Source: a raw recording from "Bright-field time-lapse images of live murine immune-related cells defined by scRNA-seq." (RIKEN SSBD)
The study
The depositors filmed single live mouse cells in bright field, then isolated each with an automated cell picker and profiled it by single-cell RNA sequencing, which gave its type. One set covers three cell lines (T cell, leukemia, hematopoietic progenitor), the other primary blood CD4+ T, CD8+ T and B cells.

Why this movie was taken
It is one of many recordings in a collection pairing live-cell images with sequencing-defined types; it was not chosen for any event and may be uneventful. It shows one cell assigned to the T cell line, from the three-line set, apparently imaged as a mixture (inferred from the file name). No treatment or control is recorded; medium, temperature and substrate are unknown. Greyscale transmitted light, Nikon Ti2-E, 20x objective, one focal plane; brightness is optical contrast and depends on focus, with no reporter. 30 frames, 1 min apart, 0 to 29 min. The field is 32 x 32 µm, enlarged 4x to 0.08 µm per pixel, so fine detail is limited by the original 0.32 µm pixels. Contrast is fixed; no frames were dropped or averaged. The crop appears re-centred on the cell each frame (inferred), so travel cannot be read.

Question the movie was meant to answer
What do the outline, size and internal texture of a live cell of this type look like in bright field, and do they change over 29 min?

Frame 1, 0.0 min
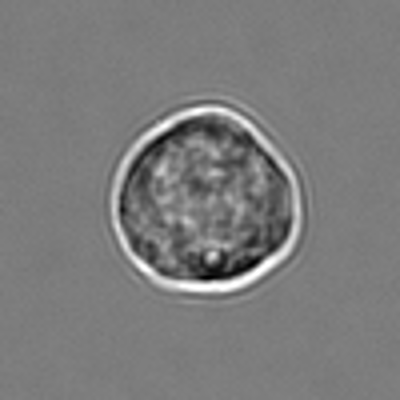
This is a single mouse T-line cell, a proliferating lymphoid cell. In such cells a large nucleus usually fills most of the volume, leaving a thin cytoplasm that holds mitochondria, vesicles and lipid droplets. Beneath the plasma membrane, an actomyosin cortex sets the outline: even tension rounds the cell, while local actin growth or cortical weakening produces protrusions or blebs. The recording asks how much outline, size and texture vary over half an hour in a cell whose type is known from its transcriptome. Without labels, contrast comes from refractive index and focus.

The cell now looks intact and only weakly polarised. It is about 14–15 µm across, large compared with a resting blood lymphocyte and in keeping with a growing line. Its continuous, sharp boundary has a flattened flank and blunt corners rather than a perfect circle, so cortical tension is probably slightly uneven, or the cell touches the substrate unevenly. It shows no leading lamella, trailing uropod, blebs or cleavage furrow. The mottled interior mixes nuclear and cytoplasmic structure, and no nuclear envelope can be traced. One compact refractile body sits in the peripheral cytoplasm near the membrane, probably a lipid droplet or vesicle, and may serve as a landmark for internal movement. Viability cannot be proved from one frame, but nothing here suggests dying.

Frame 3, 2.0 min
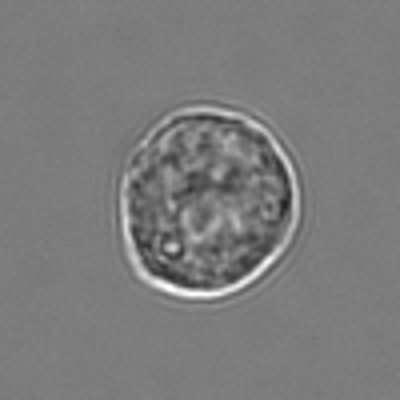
The cell is remodelling its cortex within a minute or two while keeping its overall size, so the uneven outline noted at the start is dynamic. The first flattened flank rounds out by 1 min. The surface roughly opposite the refractile body then loses its crisp rim, with cytoplasmic texture reaching the edge; by 2 min this weak stretch has moved to the neighbouring shoulder, where the rim almost vanishes. Local loss of cortical tension under a shallow bleb, or thin actin-driven spreading, would explain it, though nothing extends as a lamella. By 2 min the cell is slightly elongated, about 14 by 15.5 µm, with a new blunt corner. The rim is also thinner all round, so a change in height or focus contributes.

The refractile body ends up about 3 µm away, first moving outward and then around the periphery, with most of the movement in the second minute. Transport along microtubules, cytoplasmic flow or rolling of the cell could each carry it. The weak stretch of surface and the body shift in opposite directions, so simple in-plane rotation cannot explain both. The mottled interior keeps its pattern and orientation in the first minute, when the body already shifts, but is largely rearranged by 2 min, where organelle movement cannot be separated from rolling or focus.

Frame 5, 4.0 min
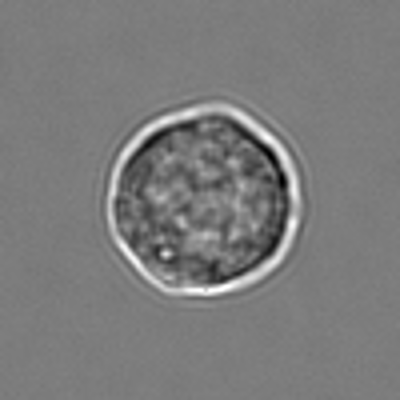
The cell keeps shifting its surface in shallow bulges and flattenings, each lasting about a minute. By 3 min a broad, low shoulder swells from one flank next to a slight inward dip. By 4 min it has largely been drawn back, leaving straighter sides and new blunt corners, one of them near the refractile body. A locally weakened cortex pushed out by internal pressure, then re-contracted by actomyosin, would explain this; brief actin-driven ruffling is also possible. No bulge persists to set up a leading edge, so this is probably shape fluctuation without stable polarity.

The refractile body moves less than about 1 µm relative to the cell, much less than earlier. Whole-cell rolling is therefore an unlikely cause of these outline changes. Its earlier shift was probably a brief episode, of unresolved cause, rather than steady transport.

The cell looks slightly wider and its rim thicker, but a focus or height change could cause both, so growth cannot be inferred.

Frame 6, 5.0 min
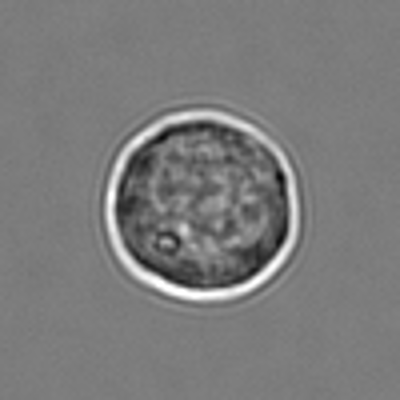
The cell relaxes towards a sphere within this minute. The straight sides and blunt corners of 4 min, including the corner beside the refractile body, smooth into a nearly circular outline about 15 µm across, with only a faint flattening left on that flank. Cortical tension has probably evened out, so internal pressure is again balanced around most of the surface. The corners were therefore short-lived, which further supports fluctuation without stable polarity.

The refractile body sits just under 1 µm further inward and changes from a compact bright spot to a broader, dark-edged ring with a dimmer centre. It has probably moved in height relative to the focal plane, through organelle motion, slight cell rolling or focus drift, so its apparent enlargement is not evidence of growth or fusion. Faint curved bands now enclose part of the central texture and could mark the edge of the nucleus, but they are too incomplete to be sure.

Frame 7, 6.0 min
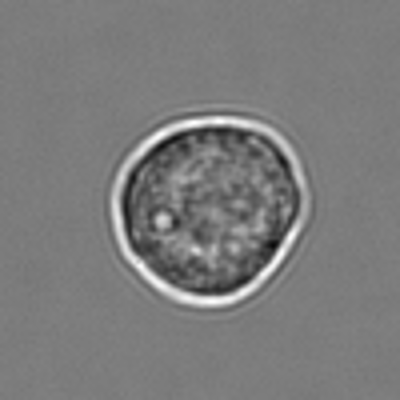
The cell loses the near-circular shape it reached at 5 min: within a minute it pushes out a low, blunt corner on the flank opposite the refractile body, with a straight, flattened side next to it. Cortical tension has probably become uneven again, so the rounding was a pause rather than a settled state. The rim is dimmer at the corner and cytoplasmic texture extends into it, which would fit a shallow bleb over weakened cortex or a small actin-driven bulge. One frame cannot separate these.

The refractile body moves about 2–2.5 µm around the periphery at nearly constant distance from the cell centre. Its earlier large shift was therefore not a single episode; movement is intermittent. Directed transport, cytoplasmic flow or partial rolling remain possible. Its centre is bright again but broader than at 3–4 min, inside a wide dark ring. A body that brightens and dims between frames while staying broad is probably lying at a different height from before, rather than growing. The curved central bands are no longer recognisable, so they cannot be taken as a nuclear edge.

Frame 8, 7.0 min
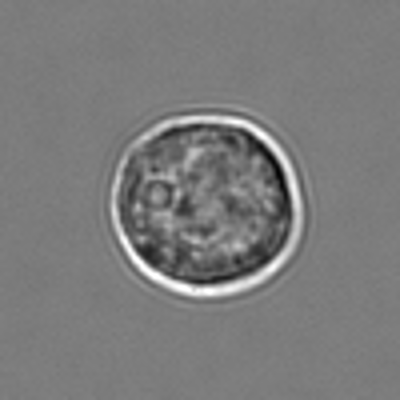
The cell withdraws the blunt corner it pushed out at 6 min, and the flattened side next to it rounds out, so that bulge also lasted only about a minute. Local re-contraction of the actomyosin cortex would explain this, though collapse of a small actin-driven bulge is possible. The surface near the refractile body now becomes a low shoulder with a dim rim and texture reaching the edge. Active deformation has therefore switched sides, again without stable polarity. The outline is slightly smaller, but a height or focus change could cause that.

The refractile body moves another 1.5–2 µm around the periphery at nearly constant distance from the cell centre, still compatible with transport, flow or partial rolling. It again appears as a broad ring with a dim centre, and curved bands partly enclose the central texture, as at 5 min. Their joint return suggests a similar optical section through the cell; a nuclear edge is more plausible than I allowed at 6 min, but unproven.

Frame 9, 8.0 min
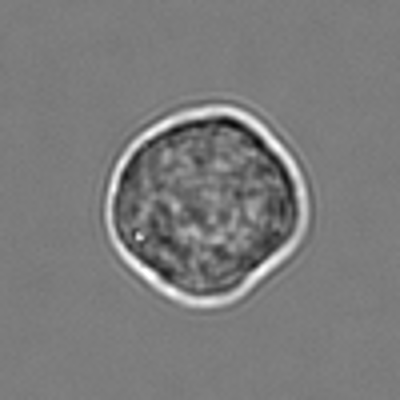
The cell reshapes again, by about as much as in each of the previous two minutes. The low shoulder near the refractile body is drawn back under a smooth, continuous rim, while a broad, blunt cap now protrudes at another pole between two flattened flanks, one of them slightly concave. With other blunt corners it makes the outline diamond-like rather than elongated. Actomyosin has probably tightened along the flanks, pushing cytoplasm into the less tense corners; a shallow bleb or actin-driven bulge is also possible. The indentation is off-centre and shallow, so it is poor evidence for a cleavage furrow. The outline measures about 16 µm across, but flattening or a focus change could explain the increase as well as any real swelling.

If the compact bright spot now near the membrane is the same refractile body, it has moved about 3.5–4 µm: roughly 35° around the cell, back against its earlier direction, and some 2 µm outward. The mottled central texture turns the same way by a similar angle, so the whole cell or its contents probably rotated and carried the body round. Rotation in the image plane cannot supply the outward part, which needs tilting or local movement as well. Its ring and the curved central bands disappear together, again suggesting a different optical section, so the nuclear edge remains unproven.

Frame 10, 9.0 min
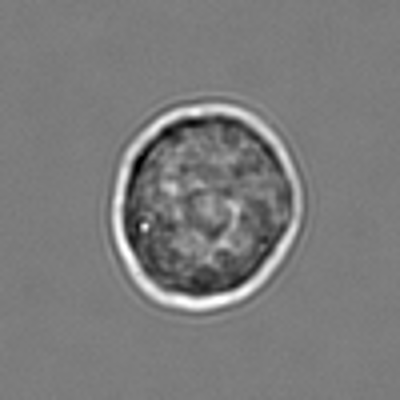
The cell becomes oval, about 17 by 15 µm, from the diamond-like shape of 8 min, and not by simply withdrawing its cap. The concave flank fills to nearly straight and the opposite flank rounds out, so the cap merges into the outline. The cell draws in by about 0.5 µm at each side and fills out along a diagonal, while its projected area hardly changes. Cortical tension has probably relaxed at the concave flank and risen at the sides, letting cytoplasm flow beneath it, without swelling. Loss of the indentation within a minute further weakens the case for a cleavage furrow. A blunt corner persists at one end of the straight flank.

The refractile body moves about 1 µm, slightly inward, and stays compact and bright, so its motion has slowed again. Curved bands reappear around a central patch about 4 µm wide without the body's ring. The link I drew between the two was therefore too strong, and this patch seems too small to be a whole lymphoid nucleus; it might be a nucleolus, a nuclear fold or overlapping organelles.

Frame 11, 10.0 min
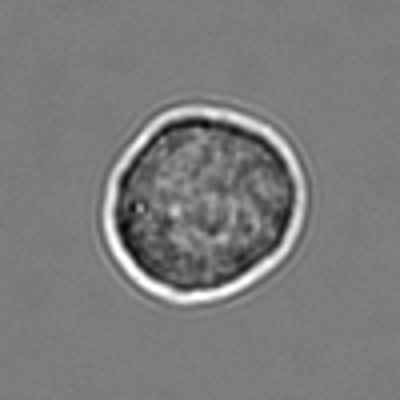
The cell redistributes its volume instead of settling into a sphere. It shortens by about half a micrometre along the former cap axis and broadens by nearly 1 µm across it, with the surface beside the refractile body moving outward and two shoulders flattening. A shift in cortical tension that displaces cytoplasm sideways would explain this without swelling, since projected area hardly changes. The straight flank from 9 min persists, so not every flattening disappears within a minute as I suggested earlier. It still shows no furrow or stable leading edge.

The pattern of flanks and corners turns by roughly 35° around the cell, while the central texture keeps its orientation. The outline has therefore been remade over a nearly still interior, probably by tension travelling along the cortex, instead of being carried round by rotation. The refractile body moves about 1.3 µm, some 15° in the same sense, at almost constant distance from the cell centre. With the interior still, local transport or flow near the cortex explains this step better than whole-cell rotation. The body dims and the central bands fragment, so some height may have changed; the central patch remains unidentified.

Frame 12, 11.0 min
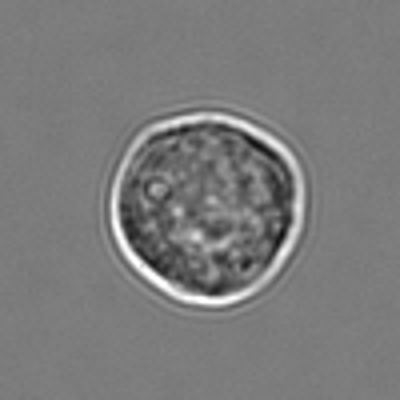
The cell moves its bulging to the side of the refractile body. The flattened shoulder next to the body swells outward by about 0.5 µm, with a dim rim and texture reaching the edge, while the surfaces about a quarter-turn to either side of it draw in by roughly 0.4–0.7 µm. Cortical tension has probably dropped beneath the shoulder and risen on those two sides, though local actin growth could also push the bulge out. The straight flank that lasted from 9 to 10 min now rounds out, so it persisted for a minute or two without becoming a stable axis. The outline measures about 0.5 µm less along both axes, which may be a height or focus change rather than volume loss.

The refractile body moves about 2 µm, some 24° around the periphery and nearly 1 µm inward. A neighbouring bright spot, if it is the same one, barely moves, and the central texture turns by only a few degrees, so whole-cell rotation is a poor explanation here; transport or local cytoplasmic flow fits better. The body returns to a broad ring, again suggesting a height change.

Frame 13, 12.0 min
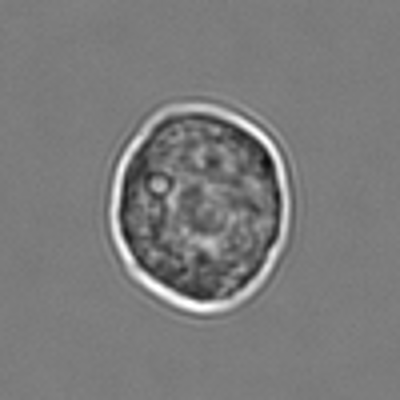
The cell changes from nearly round to clearly oval, lengthening by about 1 µm to nearly 17 µm and narrowing by a similar amount to about 14 µm. Its projected area barely changes, so cytoplasm has probably been squeezed towards the two ends by tighter cortical tension along the flanks, without swelling. The shoulder that bulged beside the refractile body at 11 min has straightened to slightly concave, while a broad cap protrudes next to it. Another faint indentation lies roughly across the cell, but both are too shallow and lopsided to indicate a cleavage furrow, and one frame cannot establish a migration axis.

The refractile body moves less than 1 µm relative to the cell centre while keeping almost the same distance from its nearest flank, so it was probably carried with the narrowing cytoplasm. Its ring and bright centre are now both sharp, and neighbouring bright spots fade, consistent with a changed optical section. A rounded central patch is again visible, possibly a nucleolus or nuclear fold.

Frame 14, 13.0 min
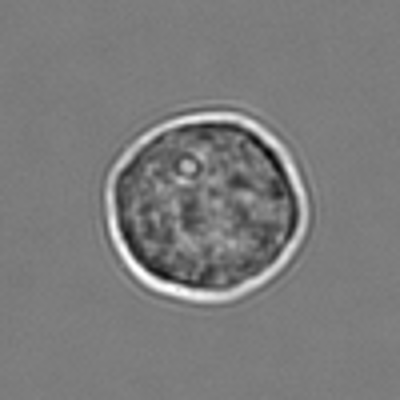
The cell gives up the oval shape of 12 min. It shortens by about 1.5 µm along its former long axis and widens by nearly 2 µm across it, reaching about 16 by 15 µm with blunt corners at opposite sides. Projected area hardly changes, so the flanks have probably relaxed while tension rose at the former ends, pushing cytoplasm sideways. The elongation therefore did not become a migration axis, and loss of the paired indentations again argues against a cleavage furrow.

The refractile body moves about 2.4 µm, some 40° around the cell at nearly constant distance from its centre. The inner texture appears to turn the same way by a similar angle, so rotation of the cell or its contents probably carried much of this step. The long axis turns by about a right angle, however, and the cell becomes less elongated, so real reshaping is needed too. The body keeps its ring and bright centre, while the rounded central patch is no longer distinct. That patch may have deformed, rolled or left focus, and its identity remains open.

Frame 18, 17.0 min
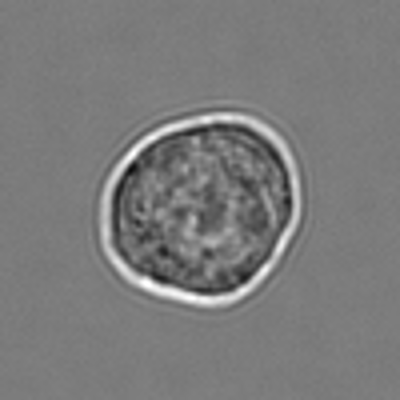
The cell keeps redistributing cortical tension over these four minutes. It first flattens into a sideways oval at 14 min, about 16 by 14.5 µm, then softens into a nearly round outline by 15 min. At 16 min the rim dims beside the refractile body and texture reaches the edge, suggesting a shallow bleb or actin-driven bulge. By 17 min that rim is continuous again, while flattening on the opposite flank has become slightly concave and the cell lengthens along a diagonal to nearly 17 µm. The larger outline at 17 min could reflect spreading or focus, and there is still no stable leading edge or furrow.

The refractile body moves outward by about 1.5 µm, then around the periphery by roughly 3 and 2 µm in successive minutes, turning back against the direction it took from 9 to 13 min. Between 14 and 15 min the interior turns about 40° with it, so rotation of the cell or its contents probably carried it. In the next minute the body goes on another 20° while the interior hardly turns, so local transport or flow must have moved it then. At 17 min its bright spot is gone, with only small dark specks further along the same course. It has most simply changed height; fusion or release cannot be excluded.

A rounded central patch about 3 µm wide persists from 16 to 17 min despite this loss, favouring local movement of the body over a wholesale focus change. The patch could be a nucleolus or nuclear fold. A thin arc inside the concave flank might be a nuclear edge or membrane fold, although rim diffraction is possible.

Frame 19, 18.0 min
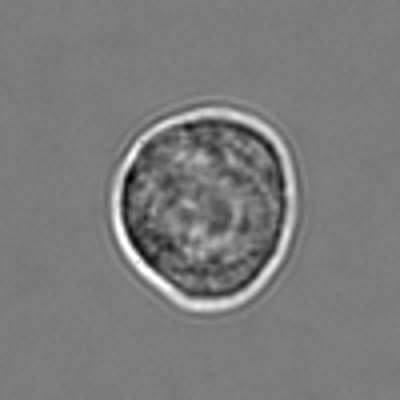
The cell draws in its sides and turns its long axis by about 45°, narrowing across the image of its old axis from about 16 to 15 µm while extending by almost 1 µm towards a new blunt cap. The concave flank fills to nearly straight, and the flank facing it straightens, leaving the cap between them. Cortical tension has probably relaxed at the concavity and risen on the other side, pushing cytoplasm into the cap. The slightly smaller projected area could reflect added height or focus rather than volume loss. The rim stays continuous around the cap, so nothing indicates a bleb, and the lost concavity again gives no support for a furrow.

The thin arc fades as its flank straightens, which favours a membrane fold or rim diffraction over the nuclear edge I considered at 17 min. The central patch, now narrower, moves less than about 0.5 µm relative to the cell, and the interior keeps its orientation within about 10°, so much of the inner structure stays put while the surface deforms. The refractile body remains unrecognisable, and its fate is unresolved.

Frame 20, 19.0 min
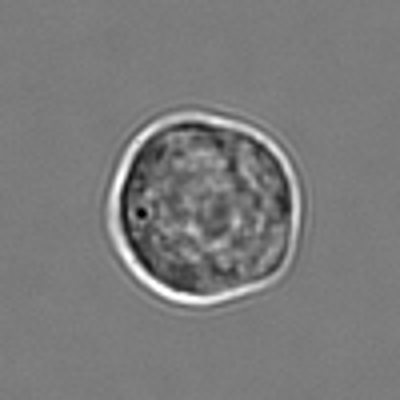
The cell pulls in the cap it held at 18 min and bulges sideways, shortening by nearly 1 µm to about 15.5 µm and widening by about 0.5 µm. One flank of the former cap is now slightly concave, while the neighbouring shoulder swells outward by up to 0.8 µm with a thin, dim rim and texture close to the edge. Cortical tension has probably risen around the old cap, pushing cytoplasm under a weaker patch of cortex; actin-driven growth is also possible. A second slight dip lies roughly opposite, but both are too shallow and off-centre to indicate a furrow.

A sharp dark spot just under 1 µm wide, with a faint bright surround, appears in the cytoplasm beneath the flank away from this bulge. It is probably the refractile body returning at another height. Transparent bodies in bright field reverse between dark and bright through focus and are nearly invisible at exact focus (PMC3928359), so its loss at 17–18 min could be its passage through the focal plane. That would favour a change of height over fusion or release, but a different granule cannot be excluded. The central patch barely moves and the interior turns by only about 10°, so local movement of the body is more likely than whole-cell rolling.

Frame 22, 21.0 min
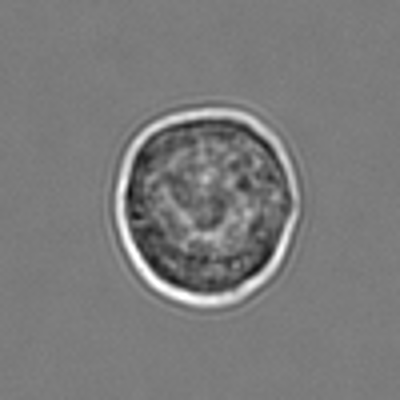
The cell makes another short-lived corner and then moves the deformation elsewhere. At 20 min the flank bordering a slight dip is drawn into a blunt point between straight sides, and the shoulder that bulged at 19 min is pulled in. By 21 min that point has broadened into a flattened cap, while a smaller corner with a dim rim appears about a quarter-turn away, beside a straight flank. Actomyosin tension is probably still shifting, although brief actin-driven growth could make the points. The cell ends about 16 by 14.5 µm, with no furrow or lasting front.

The dark spot of 19 min turns bright with a dark surround at 20 min, having moved less than about 1 µm. Such contrast reversal strengthens its identification as the refractile body changing height, while the cell's rim keeps its usual contrast, so the body moved within the cell. Only a dark smudge remains there at 21 min, probably the same body close to the focal plane, where a transparent body shows least contrast. The central patch shifts by about 1 µm at most, and a pale curved band now cradles it, possibly a nuclear fold or clustered organelles.

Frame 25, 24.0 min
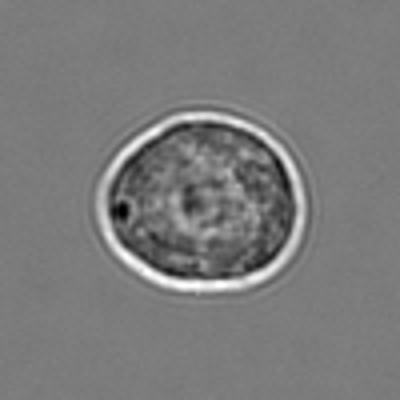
The cell turns its long axis through roughly a right angle, mostly in the last minute. At 22 min it is boxy, with shallow dips and a thin-rimmed shoulder. By 23 min one flank is clearly concave beside a blunt cap. By 24 min that cap is gone and the flank has filled out; the cell has shortened from about 16.5 to 14.5 µm and extended a new cap sideways, reaching nearly 17 µm. Actomyosin tension has probably relaxed at the old flank and tightened across the old axis, pushing cytoplasm into the new cap. With the concavity so brief, neither a furrow nor stable polarity is supported.

The refractile body is sharply dark at 22 min, fades to a smudge at 23 min and returns dark at 24 min at nearly the same angular position, which favours a brief change of height over loss. It also shows that the axis swung by reshaping, since a turn of the whole cell would have carried the body round. It ends about 1 µm farther from the cell centre but still close beneath the membrane, so the advancing cap probably carried it outward. The central patch breaks up at 23 min, so the smaller dark patch at 24 min may not be the same structure.

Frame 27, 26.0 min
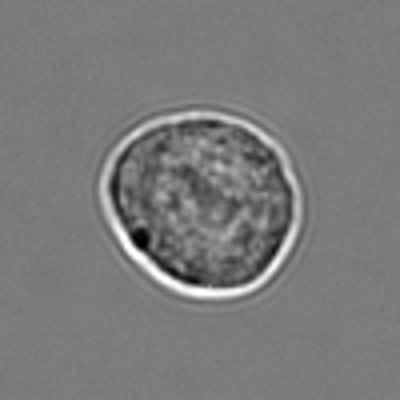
The cell relaxes its sideways elongation, then reshapes along a diagonal. By 25 min the cap beside the refractile body has rounded and drawn in slightly, while the far end becomes a blunt cap between two straight flanks. By 26 min those flanks have reshaped and the side now holding the body has flattened, with a small dip and a low bulge on the side facing it. Actomyosin tension has probably shifted again, pushing cytoplasm along the flattened side. The dip is shallow and one-sided, giving no support for a furrow.

The refractile body hardly moves in the first minute, then travels about 3 µm, nearly 30° around the periphery and somewhat inward, as its flank flattens. It stays dark and against the membrane, so its height is probably steadier than before. The inner texture turns the same way by roughly 20°, so rotation of the cell or its contents probably supplied much of this step, with cortical flow or transport adding the rest. The central patch breaks into small spots, then a diffuse band, making a single stable nucleolus harder to support, though rolling or focus could also hide one.

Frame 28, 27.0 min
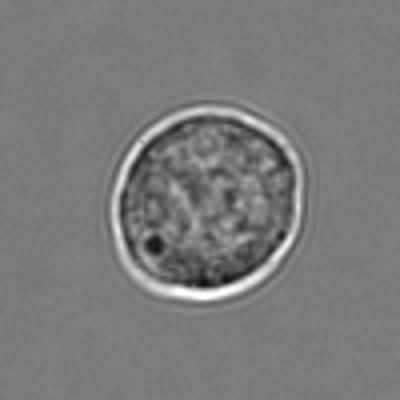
The cell swings its long axis again in one of the larger reshapings so far. It fills out the flattened side beside the refractile body by up to 1.2 µm and draws in one of the old ends by about 1 µm, so the diagonal oval is replaced by another of about 16.5 by 15 µm, turned by at least 75°. Tension has probably relaxed under that side and risen at the former ends, letting cytoplasm flow back beneath the membrane; projected area hardly changes. The dip on the facing side largely disappears, leaving a blunt corner, while a neighbouring shoulder straightens, so there is again no furrow or lasting front.

The refractile body moves only about 1 µm, partly inward, and turns about as little as the inner texture, yet a strip of cytoplasm now separates it from the membrane in projection. The membrane mainly moved away from the body at this level. That argues against the body being fixed to this stretch of side cortex, but it could still touch the surface above or below the focal plane. A pale curved band in this strip could be a membrane fold or rim diffraction. A smaller dark spot appears near the straightened shoulder, probably another granule entering focus. The diffuse central band breaks into patches, leaving the nucleus untraced.

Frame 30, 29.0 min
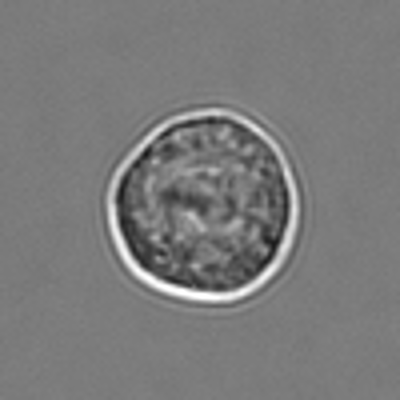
The cell keeps shifting cortical tension to the last frame. By 28 min it turns polygonal, about 16 by 15 µm, with two straight flanks meeting at blunt corners. By 29 min one corner has rounded off and one of those flanks has become slightly concave, probably through local actomyosin tightening or loss of outward pressure there, and the outline is again only weakly elongated. It ends near its 27 min size. Over 29 min its outline stays within roughly 14–17 µm, with no furrow, lasting front or sustained growth, and nothing suggests death.

The refractile body moves about 1.3 µm outward and around by 28 min, narrowing the strip separating it from the membrane, while the interior keeps its orientation, so this step was local. In the last minute the interior turns by about 20°, carrying the pale central streak with it. The body's sharp dark form is gone at 29 min, but a faint speckled ring lies at about the angle this turn would have taken it to, somewhat nearer the cell centre. The ring is therefore probably the body at another height, though loss cannot be excluded. Curved bands again enclose a dark central patch, but the nuclear edge remains unproven.

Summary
This living lymphoid cell sets its outline by balancing internal pressure against its actin-based cortex. Throughout the movie that balance shifts locally: shallow bulges, flattenings and blunt corners form and mostly vanish within one to two minutes. The cell is nearest a circle at 5 min, becomes oval at 12 min and reverts by 13 min. It swings its long axis through about a right angle between 23 and 24 min, swings it again between 26 and 27 min, and is only slightly cornered at 29 min. Uneven actomyosin tension pushing cytoplasm about probably explains this, though local actin growth could contribute; in suspended fibroblasts, myosin II forces do deform a rounded cell (PMC4275901). No bulge becomes a lasting front, and no furrow forms.

Inside, a refractile body, probably a lipid droplet or vesicle, moves intermittently through the peripheral cytoplasm. Some of its large steps, at 7–8, 14–15 and probably 12–13 min, come with a similar turn of the whole interior, so rotation carries it then. Others, at 9–11, 15–16 and 27–28 min, happen over a nearly still interior and need local transport or flow. It disappears at 17 min and returns dark at 19 min. At 29 min a faint ring is probably the same body. It most simply changes height through the focal plane, where transparent bodies are nearly invisible (PMC3928359).

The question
The movie answers partly. The outline is answered clearly: it is continuous and rounded to blunt-cornered, and it changes from minute to minute (compare 5, 12, 24, 27 and 29 min). Size is fairly clear: the cell stays about 14–17 µm across without sustained growth, but one plane cannot give volume. Texture is answered only in part. The interior is mottled and granular; it keeps its pattern over many minutes, turns as a unit in some, and is lost to height changes or rearrangement in others, and no nuclear edge can be traced reliably. Three other T-line cells of the collection are also rounded and cornered, from about 2.5 µm narrower to about the same width. A leukemia-line cell makes long tails and fine processes, so such structures would have been visible here. So few cells cannot define the type.

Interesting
1. The cell deforms repeatedly without settling on an axis, most clearly at 12–13, 23–24 and 26–27 min, and at 9–10 min the outline pattern moves round over a still interior. It may have a contractile cortex but lack a stable polarity cue or adhesion. The fluctuation is certain; its cause is a guess. Film cortical actin and myosin faster, with myosin inhibition, and on ICAM-1 with chemokine.

2. The refractile body pauses, then shifts 2–3 µm around the periphery, sometimes with the interior and sometimes alone. While bright, it looks broadest when nearest the cell centre (about 3.5–4 µm) and most compact at 5–6 µm, as if it follows a curved path under the surface. At 27 min the side membrane moves away from it, but contact above or below the focal plane is not excluded. I am fairly sure of two kinds of motion, unsure of the driver. Image lipid and lysosome dyes in 3D, with and without microtubule depolymerisation.

3. A central dark patch persists from 16 to 22 min, with the interior keeping its orientation within about 15° per minute, while the surface deforms. A similar patch lies within curved bands at 29 min. It could be a nucleolus or nuclear fold, implying that the interior is partly sheltered from cortical changes. Confidence in its identity is low, because it breaks up at 23 min. DNA and nucleolar labels with z-stacks would test this.

